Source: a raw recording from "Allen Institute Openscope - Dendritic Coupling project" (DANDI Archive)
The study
The authors image layer 2/3 or layer 5 pyramidal neurons in visual cortex of awake, head-fixed mice at two depths at once, to ask whether coupling between apical dendrites and somata depends on how well visual input matches predictions. Mice were habituated to Gabor-patch sequences and natural movies, whose patterns were violated in later sessions.

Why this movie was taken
It is one excerpt of many, not chosen for an event. Male mouse 631188 (Rbp4-Cre;Camk2a-tTA;Ai93, 144 days), free to run on a wheel, anteromedial visual area, two-photon GCaMP6f in layer 5 pyramidal neurons (brighter when calcium rises). Left: nominal depth 25 µm, aimed at apical dendrites; right: 305 µm, aimed at cell bodies. Contrast is fixed but set separately; bright cells can ghost into the other panel. Frames are motion-corrected, denoised and averages of 3 raw frames (10.7 Hz), about 0.28 s apart, 0 to 44.41 s. Scale not recorded. Forward movies: 'flower' 0.7–9.7, 'Touch of Evil' 10.7–19.7, 'flower' 20.7–29.7 and 30.7–39.8, 'Touch of Evil' from 40.8 s; blank screen between. The mouse runs at about 0–6 s, rests, runs again at variable speed from about 22 to 40 s, then rests.

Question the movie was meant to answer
Which dendrites and cell bodies change in calcium signal, when, and is there any relation to the movies, running or the other plane?

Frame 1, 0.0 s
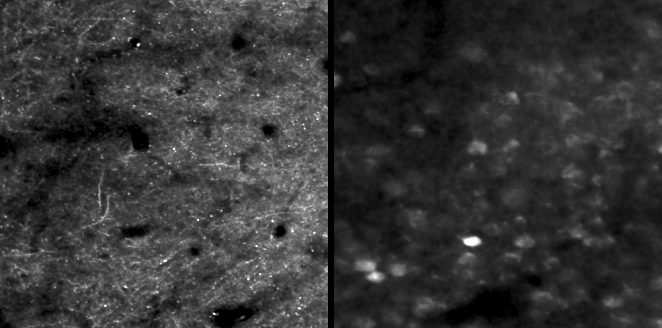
Layer 5 pyramidal neurons span both planes: their cell bodies lie in the deep plane, and their apical dendrites climb to layer 1, where the tufts branch and are known to receive much top-down input. Sensory and local input arrives largely on basal dendrites nearer the soma. Spikes can back-propagate into the tuft, and tuft calcium spikes can drive bursts at the soma. The experiment asks how tightly these compartments are coupled as familiar movies begin and end and as running changes brain state. GCaMP6f reports the calcium entry that accompanies spikes and dendritic events, smoothed over hundreds of milliseconds.

The mouse is now running before a blank screen, 0.7 s before 'flower'. In layer 1, a dense mesh of fine processes and bright points, probably spines or thin neurites cut across, surrounds a few longer dendrites lying in the plane; unlabelled blood vessels leave dark gaps. Below, most somata are dim, some with darker centres, as expected when GCaMP stays out of the nucleus. One soma is very bright and a neighbouring pair is moderately so. They may be firing, or carry high resting calcium or more indicator; only change over time can tell. No dendrite can yet be assigned to a soma.

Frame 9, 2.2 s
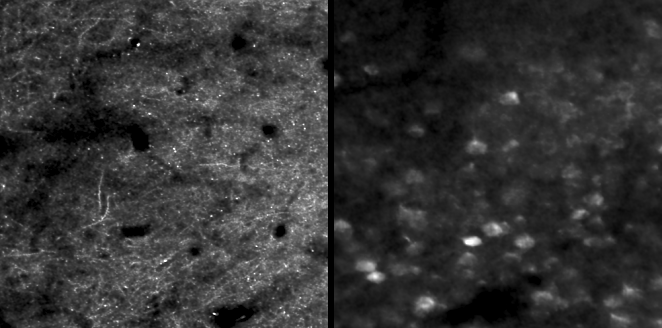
Individual layer 5 neurons fire at scattered times as 'flower' begins and the mouse keeps running; the population does not respond as one. In the deep plane, one soma brightens sharply by 1.1 s, about 0.4 s after movie onset, and has lost more than half of that rise by 2.0 s, as GCaMP6f would after a brief burst. Two neighbouring somata and a branched process, probably a dendrite, brighten most at 1.4 s. By 2.2 s another soma beside the persistently bright one has risen, as has one near the large vessel.

Visual drive could recruit these cells, with running raising their gain, but a different soma flashed at 0.3 s and another at 0.6 s on the blank screen, so one onset cannot separate visual from ongoing activity. The very bright soma dims steadily, by about a fifth over 2 s, with no upward step; slow clearance after strong earlier firing would do this, so its brightness is not all resting baseline.

The long layer 1 dendrites stay nearly constant and scattered points around them dim, with no clear counterpart to these somatic transients. The active cells' tufts may lie outside this thin plane, or the spikes may not have invaded them strongly.

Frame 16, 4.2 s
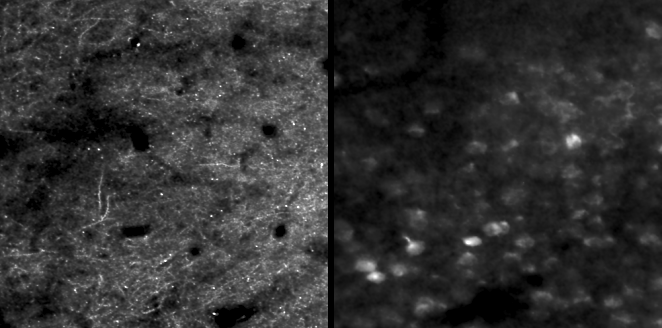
Layer 5 neurons produce a strong but brief joint response about 1.8 s into 'flower', then return to firing one or a few at a time, while the mouse keeps running. At 2.5 s many separated somata brighten together, including the neighbour of the persistently bright cell. Most then fade by 3.4 s, though the soma near the large vessel peaks at 2.8 s. Shared visual or running-related drive could align them, but chance overlap is possible.

Between 2.8 and 3.4 s, another soma and a short process joined to it light up together, dip by 3.9 s and brighten again at 4.2 s, suggesting two bouts. The process is probably a proximal dendrite, so spikes likely raised calcium in both compartments, although the frame rate cannot show which led. A further soma switches on at 3.9 s and is brighter at 4.2 s. Such staggered onsets suggest that cells prefer different movie moments or fire spontaneously. The persistently bright soma keeps dimming smoothly and has lost most of its excess signal by 4.2 s.

The long layer 1 dendrites remain steady, so even the broad somatic response at 2.5 s has no matching tuft wave in the imaged plane.

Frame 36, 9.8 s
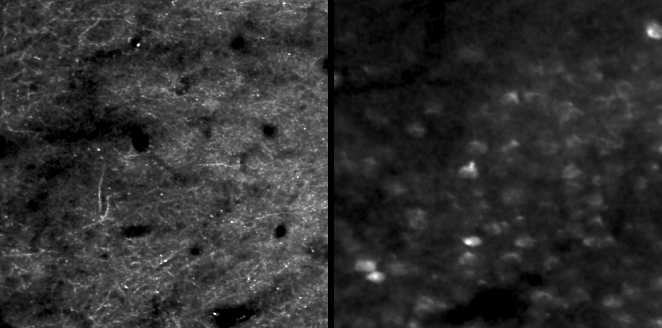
Layer 1 processes light up in a brief cluster near the end of the run, and activity in both planes then becomes sparse as the mouse stops at about 6 s. The soma active at 4.2 s fades by 5.0 s. A branched process and the cell-body-like swelling at its base are bright at 5.0 and 6.1 s, then fade by 7.0 s, suggesting spiking shared by soma and proximal dendrite. Another soma peaks near 6.1 s. In layer 1, several short processes and many points peak at about 5.0–5.3 s, then dim by 6 s. Reduced arousal or locomotor drive could explain the later quiet, but one stop cannot exclude changing 'flower' content.

Rest does not silence the cells. The soma active at 4.2 s flashes again at 7.5 s with two neighbours of each other, so the same neuron fires with and without running.

At 8.9 s a thin layer 1 dendrite lights up along its length, and it is dim again by 9.8 s. No soma clearly shares this time course: the one at the deep field's edge is still rising at 9.8 s. A local dendritic event is possible, as are back-propagating spikes from an unseen soma.

Another soma, already rising weakly at 9.5 s, is bright at 9.8 s, too close to movie offset (9.7 s) to call an offset response.

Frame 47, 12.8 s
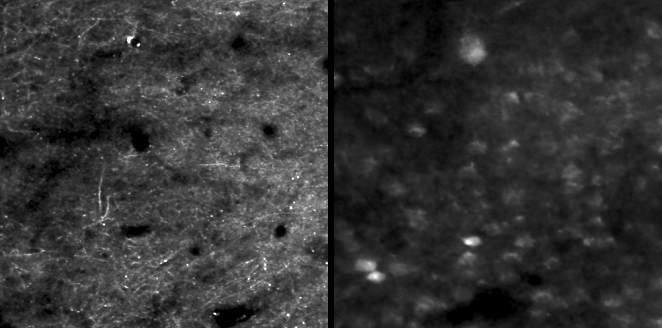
Individual layer 5 neurons keep firing in turn while the mouse rests, and a joint change in both planes comes about 2 s into 'Touch of Evil'. On the blank screen, the soma bright at 9.8 s peaks with its short process at 10.1 s, as a soma cut by the lower edge of the deep field flashes and decays within half a second. That edge soma also flashed on the blank screen at 0.6 s; here it starts just after 'flower' ends, so an offset response is possible. Another soma jumps at 11.2 s, about 0.5 s after movie onset, and several more rise weakly by 11.7 s; visual drive is plausible, but one onset cannot prove it. Layer 1 shows no process lighting with this soma.

From 12.6 to 12.8 s a large, previously faint soma brightens steeply, probably from a burst. In layer 1, a short process beside a vessel, at nearly the same lateral position, brightens over the same frames, along with a second process farther off and scattered points. Because apical dendrites rise roughly vertically, this could be back-propagation or tuft-driven bursting in one cell. Ghosting would more likely copy the broad soma at its exact place, but chance coincidence remains possible. The long layer 1 dendrites stay steady.

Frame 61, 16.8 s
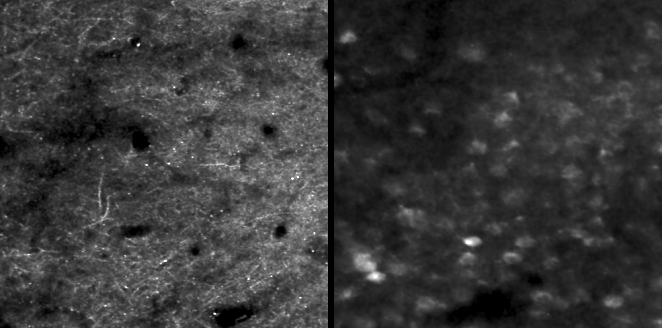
Layer 5 cells keep firing in relays while the mouse rests, and layer 1 has a second brief cluster of dendritic events, about 3.5 s into 'Touch of Evil'. The large soma from 12.8 s stays bright at 13.4 s and dims by 14.2 s, while its possible layer 1 partner is already mostly faded at 13.4 s. Thin processes generally clear calcium faster than somata, so one cell could still explain both, though a single pairing proves nothing.

A new soma flashes at 13.4 s and decays over seconds. At 14.2 s, a soma beside the large vessel and one at the field's edge are bright, just as separate layer 1 processes light up, including a branched one; those processes are dim by 14.8 s. Shared movie drive, top-down input or chance could align the planes, and no soma–dendrite match is secure.

After a quieter spell, several scattered somata rise at 16.2–16.8 s, without a clear layer 1 counterpart. Activity therefore continues without running.

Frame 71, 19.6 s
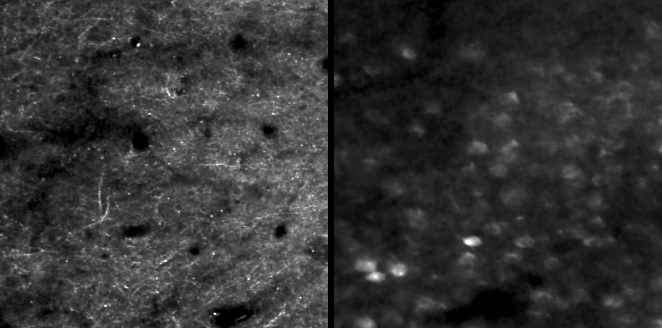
Layer 5 neurons keep taking turns to fire late in 'Touch of Evil', with the mouse still at rest, and separate dendritic events appear in layer 1. The somata bright at 16.8 s mostly dim by 17.3–17.6 s. One centrally placed soma peaks at 17.0 s, falls back, then peaks again at 18.2 s, suggesting two bouts of spiking. A soma just below it in the field joins the second bout, then decays over about a second. Shared input could align them, but they do not always fire together.

Another soma rises from 18.4 s and one at the field's edge by about 19.0 s. By 19.6 s, the neighbour of the moderately bright pair has switched on, and a short layer 1 process beside a small vessel and a thin process near the field's edge have lit up. These lie some way from that soma laterally, but layer 5 tufts spread widely, so position neither supports nor excludes one cell; a local tuft event or an unseen soma could equally explain the processes. The somatic rises at 18.4–19.0 s precede movie offset, so they cannot be offset responses.

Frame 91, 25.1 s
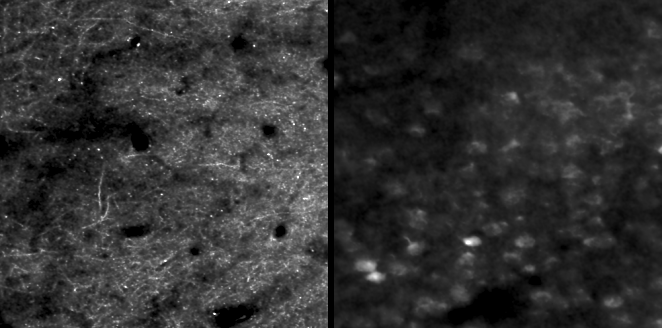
Layer 5 neurons fire in turn around the second 'flower' onset, one cell's firing repeats at the same movie time, and several layer 1 processes light up together. At 20.1 s, just after 'Touch of Evil' ends, the lower-edge soma that flashed at 10.1 s flashes again, supporting an offset response. A different soma brightens intensely at 20.4 s and decays over seconds; the 'flower' onset at 20.7 s cannot explain it.

The four somata or branched processes that brightened at 1.1–1.4 s stay near baseline after this onset. The mouse is at rest now but was running then, so locomotor state may gate the response, though one failure cannot prove it.

The soma with the attached process from 2.8–4.2 s, the same cell, begins to rise by 22.1 s, is bright at 23.2–24.3 s and fades by 25.1 s. Its firing recurs about 2.5–3 s into 'flower' even though running is now only beginning, at about 3 cm/s, so movie preference gains support. The branched process with a swollen base brightens at 24.0 s.

At 23.7–24.3 s at least six separate layer 1 processes, one beside a large vessel, light up and largely fade by 24.9 s. They coincide with the start of running as well as with movie content.

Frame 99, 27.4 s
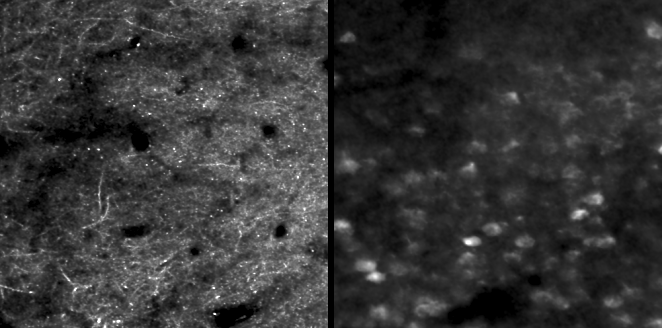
Layer 5 neurons fire in a denser relay about 5–7 s into 'flower', and the layer 1 dendrites give their strongest response so far, in two waves. The mouse runs fast until about 26.6 s, then slows sharply. A soma beside the moderately bright pair flashes at 25.4–25.7 s. By 26.0 s, three other somata rise; two peak by 26.3 s and decay, as the soma with the attached process briefly fires again. The third stays bright as its neighbour climbs until 27.4 s, suggesting more prolonged or repeated spiking.

A long layer 1 dendrite, previously hardly visible, lights up along its length at 26.3–26.5 s and is mostly faded by 27.1 s. A dendritic calcium spike or back-propagating burst could do this. A second process joins at 26.5 s. By 27.4 s a different and larger set of branched processes lights up elsewhere, covering nearly twice the area active at 26.5 s, so separate tufts take turns. This second wave comes as running slows to about 3 cm/s, so fast running at that moment is not needed; movie drive, recent arousal or their combination could raise activity in both planes.

No soma is a secure partner.

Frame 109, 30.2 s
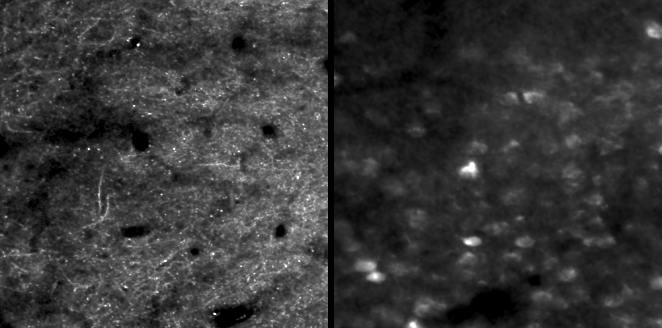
Layer 5 tufts reach a broad peak late in 'flower', activity then thins out, and cells fire again as the movie ends. At 27.7 s several branched layer 1 processes are bright together, at the peak of the widest dendritic response so far, although the mouse has slowed to about 3 cm/s; most are dim by 28.2 s. A large soma beside the big vessel rises at 27.7 s, stays bright through 28.2 s and halves by 28.8 s. A forked layer 1 process near its lateral position starts at 27.4 s and follows the same onset, a plausible partner, but it stayed dark when that soma fired at 2.8 s. Layer 1 then stays mostly quiet apart from brief events at 29.6 s.

Running resumes. By 29.9 s the soma with a short attached process brightens abruptly, peaking at 30.2 s. It is the same cell that peaked at 10.1 s, again as 'flower' ended; a weak earlier rise means movie content just before the end could drive it. The lower-edge soma flashes too, as after the previous two movie endings and in both 'flower' and 'Touch of Evil', which favours a true offset response. A second edge soma was rising by 29.3 s, so offset cannot have started its activity. None has a clear layer 1 counterpart.

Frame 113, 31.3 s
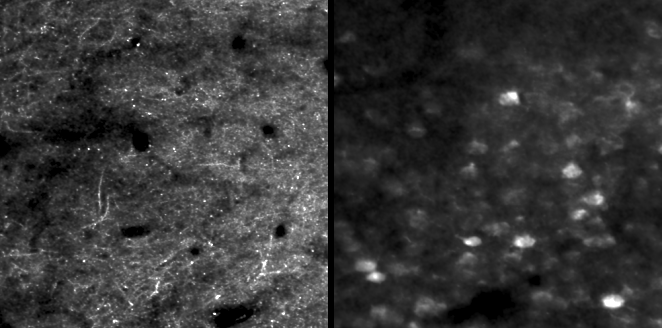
Layer 5 activity builds into one of the broadest joint responses so far as 'flower' restarts at 30.7 s and the mouse runs. The soma–process pair from the blank screen has lost about half its rise by 30.7 s, fitting a brief burst. Two other somata are already bright at 30.7 s and peak at 31.0 s; allowing for visual delay and frame averaging, they may have started before the movie could drive them. One of them also rose across the previous 'flower' onset.

By 31.3 s, about 0.6 s after onset, several more somata have brightened, two of them neighbours. Three somata and the branched process with a swollen base are the same ones that responded at 1.1–1.4 s, to the same movie and again during running. They did not respond at the 20.7 s onset, when the mouse was still. Visual drive gated or amplified by running fits all three onsets, although three trials cannot exclude slow changes in arousal.

In layer 1, activity spreads from 30.7 s, and separate branched processes are bright by 31.3 s. One lies laterally near a soma already bright at 30.7 s. Back-propagation takes only milliseconds, so this delay would suggest a later burst, a separate tuft event or another cell.

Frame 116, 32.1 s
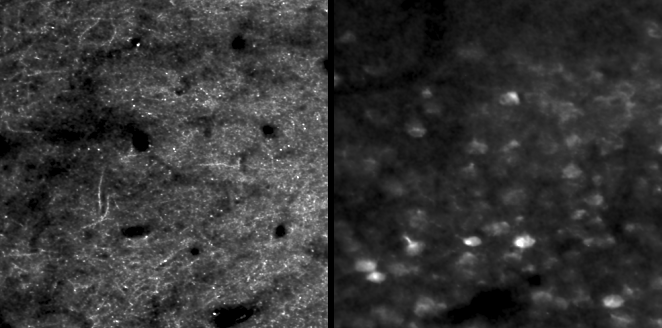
The joint response after 'flower' onset breaks up within a second, and layer 5 neurons return to taking turns while the mouse keeps running. In layer 1, the branched processes are slightly weaker at 31.6 s, have lost most of their signal by 31.8 s and are close to background by 32.1 s, whereas the two neighbouring somata and the soma near the field's lower edge fade more gradually through 32.1 s. Calcium transients are known to be slower in layer 5 somata than in their dendrites (PMC6974354), so this difference does not show that tuft and soma fired separately. The branched process with the swollen base also dims by 31.8 s.

One already bright soma instead climbs to a peak around 31.6 s, suggesting further spikes, but layer 1 shows no new event with it. The soma with the attached process that fired at 2.8–4.2 and 23.2–24.3 s lights up at 31.8 s and strengthens by 32.1 s, as another soma rises modestly. This bout begins only about 1.1 s into 'flower', earlier than in the previous showings, so the movie does not fix all of its firing. Continued running cannot by itself explain why some cells fall as others rise.

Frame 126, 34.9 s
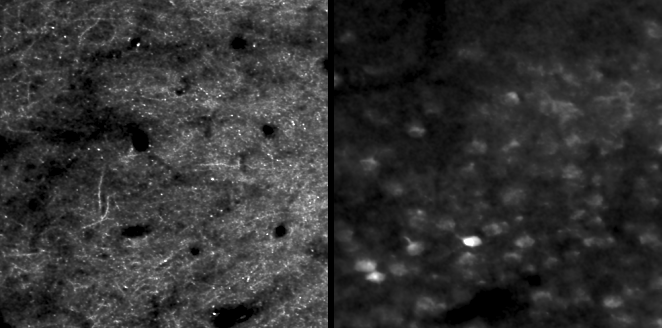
One layer 5 soma and separate layer 1 processes light up in the same frame, giving a good candidate for coupling, before activity thins out while 'flower' plays and the mouse runs. A previously faint soma flashes by 32.4 s, stays near its peak at 32.7 s and fades over the next 1.5 s. An upright layer 1 process and a beaded horizontal one appear with it at 32.4 s, weaken at 32.7 s and are nearly dark by 33.0 s, consistent with faster clearance in a tuft. A faint patch directly over the soma may be a ghost, but the separate thin processes cannot be. The same soma fired less strongly at 11.2–11.5 s, at rest, and these processes stayed dark. If they are one cell, only its larger burst engaged the tuft.

The persistently bright soma climbs again from 32.7 s with its attached process, so its earlier brightness was partly activity, not just high baseline. The other soma–process pair fades, then flares by 33.2 s, about 2.5 s into 'flower'. Its bouts come at similar movie times in all three showings, at very different running speeds, which supports movie drive. A beaded layer 1 neurite brightens with it and fades by 34.4 s, without a secure soma. By 34.9 s only weak, scattered somatic rises follow.

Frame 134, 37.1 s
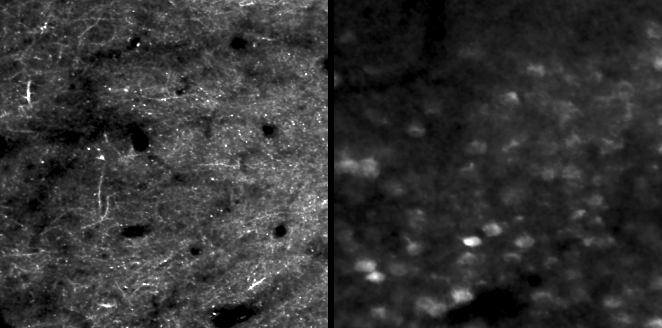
Layer 5 neurons rebuild from the lull into a staggered relay about 5–6 s into 'flower', with the mouse running fast. One soma, with stubs of its dendrites visible, climbs by 35.8 s. The neighbour of the persistently bright cell rises from 36.0 s and peaks at 36.3 s, together with the soma–process pair seen earlier and a soma in a corner of the field; all then decay, as after brief bursts. The same three cells fired together at 26.3–26.5 s, the same point in the previous showing, which supports movie drive, although the mouse was running fast both times.

Layer 1 has two waves. Several separate processes light up at 35.8 s and fade by 36.3 s; another, larger set appears between 36.9 and 37.1 s. Three separate processes in this second set rise in the same frames as one soma beside the large vessel. The same soma and the same three processes also lit together at 14.2 s, at rest and during the other movie, and at neither time did the soma fire without them. That repeat makes one neuron's soma and spreading tuft the likeliest reading, though shared input to two cells could still mimic it.

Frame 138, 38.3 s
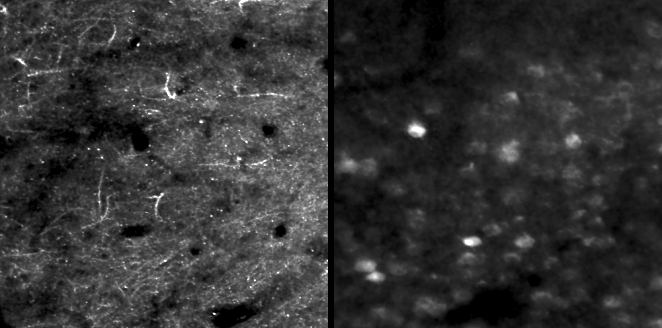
Layer 5 tufts produce one of their most widespread responses so far about 7.5 s into 'flower', joined by a few somata, as the mouse nears the end of its run. First, the soma–tuft pair from 37.1 s fades: its layer 1 processes are weak by 37.7 s and the soma by 38.0 s, as expected if one cell cleared calcium faster from its thin dendrite. Another soma, near the persistently bright cell, peaks modestly at 37.7 s.

At 38.0 s, several separate layer 1 processes light up, and by 38.3 s more than ten are bright. A soma rising by 38.0 s lies laterally near one of them, making another plausible pairing. A second soma rises weakly at 38.0 s and strongly by 38.3 s.

Also at 38.3 s, the ring-shaped soma that flashed at 32.4 s flares abruptly, probably in a burst, and the same upright and beaded layer 1 processes light with it again. This repeat strengthens the case that they are parts of one neuron, although so many tufts are active that chance overlap is not excluded.

Top-down or movie input shared across several tufts could explain the wider near-synchrony, as could back-propagation from unseen somata. It precedes movie offset by 1.5 s, so the movie's ending cannot be the trigger.

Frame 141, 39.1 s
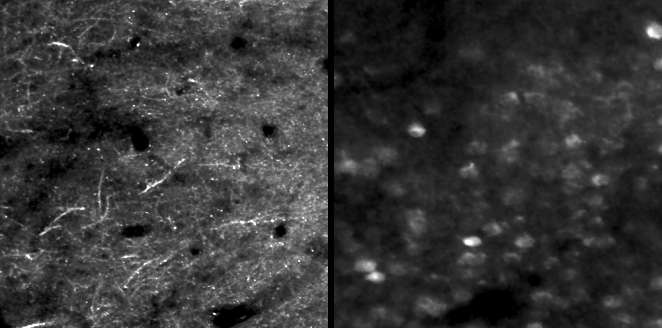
Layer 5 tufts hand over within about half a second from one active set to another, about 8 s into 'flower' and near the end of the run. The layer 1 processes lit at 38.3 s fall to roughly half by 38.5 s and are dim by 38.8 s. Different branches, faint at 38.5 s, then emerge at 38.8 s; one set is already weakening by 39.1 s, while about ten others are at their brightest. Input shared by several tufts could produce such successive waves, as could bursts back-propagating from different neurons.

The ring-shaped soma stays bright at 38.5 s and then decays steadily, fitting a single burst, while its candidate layer 1 processes are already dark at 38.8 s. A soma at the field's edge switches on at 38.8 s and brightens further by 39.1 s, when another soma peaks at some distance. Their timing overlaps the second tuft wave, but no pairing is secure.

The soma with a short attached process, the cell that peaked at 10.1 and 30.2 s, also climbs between 38.8 and 39.1 s, before movie offset. Its activity may therefore reflect late 'flower' content or ongoing firing rather than the movie's ending alone.

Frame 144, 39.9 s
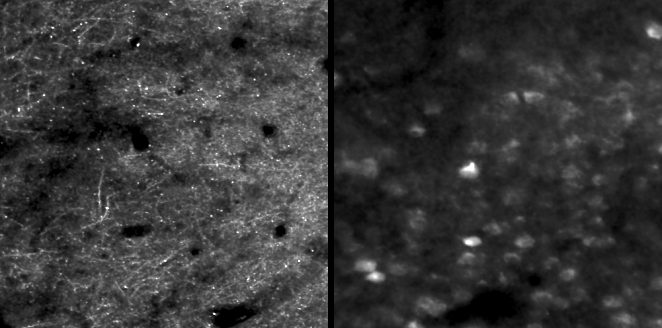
Layer 5 tufts fall quiet in the last half second of 'flower' while one soma keeps firing, and another flashes just as the movie ends. The second layer 1 wave weakens by 39.4 s and is mostly gone by 39.7 s, leaving scattered points. The soma with the short attached process instead climbs through 39.4 and 39.7 s and stays very bright at 39.9 s. GCaMP6f rises much faster than this, so the cell probably fired repeatedly, without a new tuft event in the imaged plane.

Its rise began before offset, so the movie's ending cannot have started it. Its activity about 8.5–9.5 s after each of three 'flower' onsets favours late movie content, and its firing at rest near 10 s means running is not required.

The lower-edge soma behaves differently. It is at baseline through 39.7 s and jumps by 39.9 s, immediately after offset, as it did after the three earlier movie endings. This is the clearest offset-locked response here.

The ring-shaped soma keeps decaying. A structure crossed by a dark gap, probably a soma shadowed by a small vessel, brightens gradually, as it did around the two earlier 'flower' endings.

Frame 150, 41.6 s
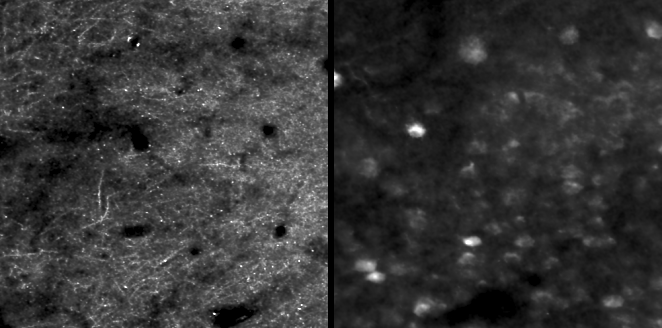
Layer 5 neurons change activity in both planes between the movies, then recruit a different group after 'Touch of Evil' starts. The lower-edge soma peaks at 40.2 s, completing its fourth flash after a movie ending, and the soma with the short attached process fades from then, as the run ends. From 40.2 to 40.8 s several layer 1 branches light up at nearly the same lateral position as a soma at the deep field's edge, which brightens from 40.5 s with thin processes beside it. Those branches are mostly gone by 41.3 s while the soma stays bright. One bursting cell with faster calcium clearance in its tuft is possible, and a ghost would not explain the branches. Another soma beside the large vessel flares too, with no clear tuft match. Movie offset, stopping the run or spontaneous activity could drive these.

From 41.1 to 41.6 s, several separated somata rise. Two repeat their response to the first 'Touch of Evil' onset near 11.2–11.5 s, at rest both times, which supports visual drive without running, and the ring-shaped soma is again one of the strongest. Its candidate layer 1 processes, bright at 32.4 and 38.3 s, stay dark now, when its somatic signal is smaller. The large soma from 12.8 s also brightens to about half its earlier size, with hardly any signal in its possible partner.

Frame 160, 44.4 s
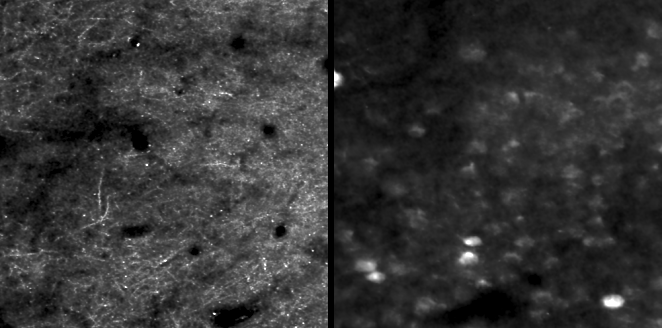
Layer 5 neurons quiet after the early 'Touch of Evil' response, then a new group fires about 3 s into the movie with the mouse at rest. Most somata active at 41.6 s fade by 42.2 s, although the ring-shaped one brightens again at 42.5 s, suggesting a second bout of spikes, still without its candidate layer 1 processes. By 43.6 s, the soma with the short attached process flares and fades by 44.4 s. It is the cell active near each 'flower' ending, so it is not selective for late 'flower' content. A lower soma climbs to a stronger peak at 43.9 s, close to its 13.4 s peak in the first showing, which supports movie drive at rest.

The edge soma from 40.5 s brightens again, more strongly, with its thin deep processes, yet the layer 1 branches that accompanied it then stay dark. Either its tuft was not engaged this time or those branches belong to another cell. A soma beside the persistently bright cell flares at 44.4 s.

In layer 1, a beaded process lights up by 42.5 s and stays partly bright, as it did near the same time in the first 'Touch of Evil', suggesting repeated events or an axon rather than one brief dendritic spike. Other short processes appear at 43.9–44.4 s.

